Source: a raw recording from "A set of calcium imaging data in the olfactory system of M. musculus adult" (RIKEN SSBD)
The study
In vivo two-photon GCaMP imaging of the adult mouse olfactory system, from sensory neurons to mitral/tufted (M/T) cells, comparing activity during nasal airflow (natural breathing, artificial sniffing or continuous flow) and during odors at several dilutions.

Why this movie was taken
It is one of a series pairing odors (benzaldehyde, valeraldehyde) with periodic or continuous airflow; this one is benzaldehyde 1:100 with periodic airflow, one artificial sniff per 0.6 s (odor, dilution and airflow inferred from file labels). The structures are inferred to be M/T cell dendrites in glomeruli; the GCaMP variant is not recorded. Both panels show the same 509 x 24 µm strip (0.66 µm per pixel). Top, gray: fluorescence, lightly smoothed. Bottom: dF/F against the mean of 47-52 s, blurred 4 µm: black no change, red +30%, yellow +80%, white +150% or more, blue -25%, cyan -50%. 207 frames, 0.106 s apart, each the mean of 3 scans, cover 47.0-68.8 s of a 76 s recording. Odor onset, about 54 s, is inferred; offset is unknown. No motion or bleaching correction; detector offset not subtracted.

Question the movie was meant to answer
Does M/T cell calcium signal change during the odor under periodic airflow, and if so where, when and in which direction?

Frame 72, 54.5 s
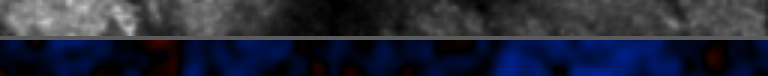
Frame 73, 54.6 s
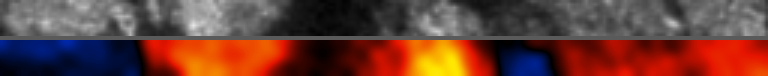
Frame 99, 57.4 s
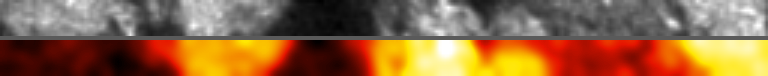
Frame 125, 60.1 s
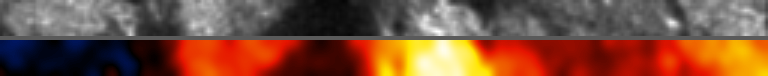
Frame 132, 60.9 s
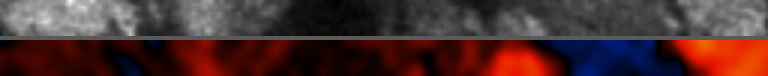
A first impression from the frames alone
One probable glomerulus changes its sniff phase with benzaldehyde and stays out of step after the odor response ends. Seen: before odor this domain beats with its neighbours and swings hardest (about ±12%). At 54.6 s it is a sharply bounded low spot while the adjacent patch is already near +65%. It then peaks about 0.17 s late on odor sniffs, and about half a cycle late after 61 s, with its swing cut to about ±4%. It rises while its neighbour falls at 64.1, 65.9, 66.5, 67.2, 67.7 and 68.4 s. Known: M/T phase can depend on odor, on input strength and on inhibition. Inference: the phase outlasting the odor response by 8 s suggests a history-dependent state, such as inhibition clipping the early airflow peak, slower sensory input, or a shift from tufted-like to mitral-like timing. A fixed latency of this glomerulus cannot explain it, since it was in step before odor.

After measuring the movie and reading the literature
Benzaldehyde reverses one glomerulus's beat, even after odor
In a mouse olfactory bulb, one small patch of nerve-cell branches pulses in time with its neighbours during artificial sniffs, falls behind during a benzaldehyde odor, and then pulses about half a cycle out of step until the movie ends, about 8 seconds after the main odor response, in 2 of 2 benzaldehyde recordings and 0 of 2 valeraldehyde recordings with periodic airflow.

The first reader's observation is real. One small rounded domain (D), probably a glomerulus, beats with its neighbours before odor (lag 10 ms, largest swing of the measured regions). On the first benzaldehyde sniff it rises about 0.17 s after the strong patch, runs about 175 ms late during odor, and from 61.5 to 68.8 s is about 321 ms late in a 598 ms cycle (95% 297-346), with its swing cut from 27% to 10%. It moves opposite to its neighbour in 0 of 12 sniffs before odor and 12 of 12 after. A scan of every pixel finds only this domain reversed. Subtracting background strengthens the effect; the averaging of three scans is the same for all regions and cannot invert one.

It repeats in 2 of 2 benzaldehyde trials (the second weaker, 10 of 12 sniffs) and in 0 of 2 valeraldehyde trials, where the same pixels respond in phase. All are one field, apparently one animal, so the claim covers one domain. Smaller post-odor phase shifts, up to about 100 ms, occur in other patches too.

The interpretation needs changing. The reader argued that a fixed latency cannot explain the shift. But D has a late benzaldehyde response of its own: it rises 0.17-0.19 s after the strong patch in 4 of 4 benzaldehyde trials, including 2 under continuous airflow where there was no prior rhythm. The exact delay depends on which patch is the reference. A simple sum of the airflow rhythm and this odor rhythm does not reproduce the phase during periodic sniffs, so the two must combine nonlinearly or the delivery differs.

What keeps D reversed after odor is unresolved, and the tests that would decide it cannot be run here: there is no odor trace, no sensory-terminal signal and no drug data. Sniff-locked suppression of raised tonic activity is slightly favoured, since D's mean climbs in 4 of 4 benzaldehyde trials and the main movie fits an inverted airflow component. The second trial hardly supports that fit, and the swing does not significantly follow the mean. Residual benzaldehyde remains a close rival. The 'history-dependent state' is therefore not established; persistence is seen to 68.8 s, its end is not.

The nearest paper I opened (PMC8578712) reports odor-specific glomerular latencies over about 250 ms, which covers the late response. The after-odor reversal is what remains, and the likely source paper (Iwata et al. 2017), whose titled subject is airflow-based phase coding, could not be opened and may contain it. I score this as a solid new case of a known kind with an interesting, unexplained after-effect.

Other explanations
1. Residual benzaldehyde in line or mucus giving a late weak response after odor, about 0.35. For: post lag versus C (+257 to +294 ms) is close to the continuous-airflow odor lag. Against: D's swing does not decay over 7 s and its mean rises; the main-movie fit gives a negative odor part (-0.19), movie 19 +0.08. Odor trace missing, so not excluded. Lack of rhythm under continuous flow does not decide, because steady flow would carry residue steadily.
2. Slower sensory input or receptor adaptation, including loss of airflow sensitivity. Could underlie the late response; needs sensory-terminal imaging. About 0.15 for the post-odor part.
3. Tufted-like to mitral-like shift. No cell-type information; untestable.
4. Motion, neighbour light or neuropil. Below 0.03: one sharp domain, odor-specific in the same field, stronger after subtraction.
5. Unstable baseline phase. Below 0.03 within 47-54 s: 0 of 12 pre-odor sniffs opposite in 4 of 4 periodic movies. Longer baselines were not available.
6. Slow indicator alone. Rejected: the same pixels follow valeraldehyde in phase.

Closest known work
Nearest opened: PMC8578712 (passages). It describes odor- and glomerulus-specific response latencies over about 250 ms, already in sensory input, and M/T glomeruli suppressed by odor. That covers D's late benzaldehyde response. Left as new relative to it: an inverted rhythm on clean-air sniffs after the odor.

Others:
- Iwata et al. 2017 Neuron (no PMC id, not opened): likely the same dataset; odor-dependent phase over airflow-driven rhythm. Persistence after odor unknown, and it may already cover this.
- PMC7378796 (passages opened): sniff-locked phase in sensory neurons and M/T cells; GCaMP6f 75-100 ms behind spikes. Compares brain states.
- PMC13116878 (passages opened): airflow-driven basal glomerular activity; no phase after odor seen.
- PMC3610170 (passages opened): M/T imaging; offset responses can reflect sniff bursts, whereas here sniffing is artificial.
- PMC4672005 (passages opened): M/T temporal profiles change with adaptation.
- PMC5179112 (abstract only): respiration-locked excitation then inhibition in M/T cells; a possible mechanism.
- An M/T 'odor afterimage' paper (from memory, searched in a check, not found): a lead only.

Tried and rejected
- Neighbour or out-of-focus light: dark-tissue subtraction leaves the reversal.
- Reference drift: E's absolute phase is stable.
- Noise: the other-frequency control passed in 4 of 4 periodic movies and failed in the 2 continuous ones, as expected.
- Linear replacement of airflow drive by odor drive: failed. My earlier draft rated such mixing at 0.8; withdrawn.
- Claim that the swing grows in movie 19: within error (4.2±1.7 to 7.5±2.0%), dropped.
- Second antiphase strip near x 150 in benzaldehyde trials: amplitude about 2-3 SE, lag -240 and -150 ms, below threshold; not claimed.
- 'No rhythm' after odor in continuous flow: true over the whole window (3.5±1.6, 3.0±1.6%), but one third of movie 17 reaches 12.0±2.3%, so D fluctuates there too.
- Landmark centroid as a motion test: 0.2-0.7 px at sniff frequency in every epoch, probably contaminated by brightness change; not proof either way.
- Movie 24 has onset near 56 s; first windows were redone.
- Not only D shifts after odor: C and F lag E by about 75-100 ms after valeraldehyde, and A and B lag by about 70-77 ms after benzaldehyde. D is the extreme case, not the only one.

